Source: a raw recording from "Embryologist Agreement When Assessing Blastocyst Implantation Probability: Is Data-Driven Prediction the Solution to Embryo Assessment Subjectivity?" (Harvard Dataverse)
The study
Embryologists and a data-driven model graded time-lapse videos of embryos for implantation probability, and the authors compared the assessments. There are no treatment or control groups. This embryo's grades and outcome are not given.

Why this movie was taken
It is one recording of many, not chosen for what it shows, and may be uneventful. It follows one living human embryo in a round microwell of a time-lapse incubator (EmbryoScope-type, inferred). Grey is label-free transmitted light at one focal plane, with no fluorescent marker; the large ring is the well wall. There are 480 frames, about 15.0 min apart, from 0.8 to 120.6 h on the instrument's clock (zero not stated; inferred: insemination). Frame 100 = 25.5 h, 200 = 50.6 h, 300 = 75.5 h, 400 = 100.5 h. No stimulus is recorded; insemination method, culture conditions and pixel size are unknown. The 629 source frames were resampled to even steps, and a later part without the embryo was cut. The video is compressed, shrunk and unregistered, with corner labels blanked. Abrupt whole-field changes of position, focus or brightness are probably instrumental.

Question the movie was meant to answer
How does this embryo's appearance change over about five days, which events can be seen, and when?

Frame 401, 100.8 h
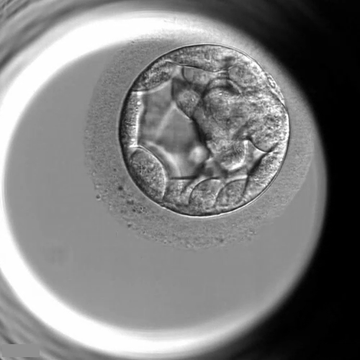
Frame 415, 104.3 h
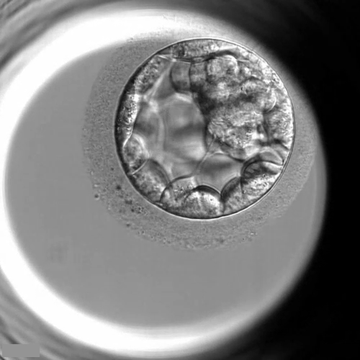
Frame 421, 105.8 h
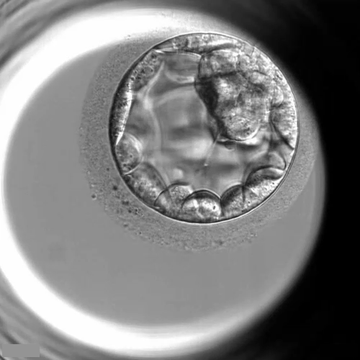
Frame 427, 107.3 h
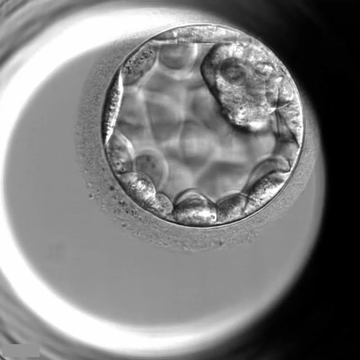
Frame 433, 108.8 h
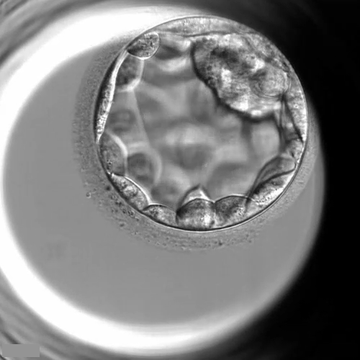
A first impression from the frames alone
The zona is squeezed or lost from beneath a nearly fixed outer marker as the blastocyst expands. Seen: the blastocyst edge moves out by more than half its radius, while a dark speck at the outer margin of the zona drifts outward only slightly. By eye on the contact sheets, the speck's distance from the embryo centre rises by about a tenth. An incompressible shell between them would have pushed it out by about a fifth. The shell volume beneath the speck would then fall to very roughly a third. This adds to the earlier excess-thinning note, because the speck acts as a material marker and does not depend on seeing the faint outer edge. Inference: pure stretch, or erosion of the outer face alone, would not bring the speck this close to the embryo. Radial compression with water loss from the gel, or dissolution from the inner face by trophectoderm proteases, would. Caveat: a speck lying out of the equatorial plane, or partly stuck to the well, would bias this.

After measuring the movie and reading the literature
Egg coat's inner part crowds during expansion
In one human embryo, grains in the inner half of its clear coat crowded together more than stretching alone predicts as the embryo swelled, while the outer half did not; a second embryo did not show this crowding, and the cause is untested.

Two tests that the claim needs are missing or negative. Stretch out of the image plane cannot be measured in one focal plane, and the only other measurable embryo, QJED, did not show convergence of zona marks (J 1.16, 11 marks). What follows is about one embryo.

The first reader followed one speck at the rim of the zona pellucida and inferred that the gel beneath it shrank to about a third. The speck is real and belongs to the zona: it moves with the embryo while a mark on the dish drifts separately. The amount is not supported. Volume beneath it is 0.82 at frame 436 and 0.78-0.95 at 443-470, with wide errors; a second outer speck gives 0.57-0.83.

The zona is thick and grainy, so I tracked its texture between 100.8 and 109.6 h. Of 183 marks, 124 passed a forward-backward check. Growth of a constant-volume shell makes r^3 a straight line of slope one. The slope is 1.02 at frames 416 and 426 and 0.89 [0.87-0.92] at 436, when the embryo's edge lies at 109.6 px against 105.2 predicted by the marks. The departure is graded, from 0.38 beside the embryo (least reliable) to 1.13 outside. A strain measure needing no centre gives the inner half below one in 4 of 4 sectors (0.47-0.82) and the outer half 1.02-1.07 in 3 of 3; at 426 the contrast is still slight.

Could tracking or projection produce this? A synthetic incompressible zona around the real embryo returned 1.006, with a small spurious gradient (0.92 to 1.08), far less than that seen. Marks simulated out of plane give the wrong sign. Unequal stretch in the unseen direction remains possible.

Biologically, the inner zona seems pressed thinner than stretching requires, while the outer zona mainly stretches. Convergence of surviving grains favours compaction, but fewer of the innermost marks survive than in the control (17 v 37), which dissolution could also explain. Water loss, fibre realignment and protease action were not tested. The embryo edge lying beyond the marks' prediction does repeat in QJED (95.8 v 89.3 px), which fits compaction, inner loss or geometry. UHIK was not measurable and YCLX hardly expanded.

The record reports nothing on the zona; the source paper was not found. Thinning during expansion is well known, and zona volume loss by fluid outflow under external load is published. A depth-resolved balance in an expanding embryo was not found in ten searches.

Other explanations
1. Incompressible stretch plus geometry (unequal out-of-plane stretch, limb overlap, centre or circle error): about 30%. Marks simulated 20-40 px out of plane give J above 1, not below; edge-profile shape is alike at 401 and 436; centre error cannot alter the affine result. Unequal out-of-plane stretch is not excluded and was not testable in one plane.
2. Dissolution at the inner face as main cause, for example by proteases: about 17%. It fits the edge excess in both embryos, QJED's lack of convergence and the missing innermost marks; it does not predict convergence of surviving marks. It may coexist with compaction.
3. Hidden fluid gap at 401: about 3%. Zona texture starts near 86 px against an edge at 84.3; about 7 px would be needed (my estimate).
4. Outer-face erosion: cannot explain convergence of marks inside the shell; it may still occur.
5. Speck stuck to the well: excluded; the dish mark drifts -15 px in y while specks move with the embryo.

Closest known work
Nearest, PMC7979617 (passages read): compressed and indented oocytes, zona volume changes through fluid outflow; zona with a radial inner ~50% and a tangential outer ~30%. Same: compressible, layered zona. Differs: external loading, oocytes, whole-zona volume. Left as new: a depth-resolved strain map from marks in the zona of an expanding human blastocyst, in one embryo.
PMC11595650 (passages read): 2184 human blastocysts, zona thickness falls about 50-55% from full blastocyst to biopsy, ascribed to pressure and possibly proteases. Thickness only.
PMC12985992 (one passage read): thinning by pressure plus protease dissolution.
PMC5714996 (passages read): stretched collagenous membranes lose volume by water efflux; not zona.
PMC3458926 (passages read): bovine zona inner and outer layers differ in stiffness and mesh.
PMC7443135 (passages read): models oocyte zona as compressible.
PMC10538025, PMC5911372, PMC6805156 (passages read): early zona thinning, mouse hatching, ZP4 loss; no zona volume balance in the passages read.

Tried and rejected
A circle fit on the darkest line drifted inward and was discarded. First-crossing fits are good to 436 and poor after about 441, so late frames use hand circles with +-2 px. D and E tracks jump after 459 and were not used. UHIK fits rejected. Not run: out-of-plane stretch (one plane only), refractive contrast, reversibility on collapse, depth maps after 436, marks in YCLX.

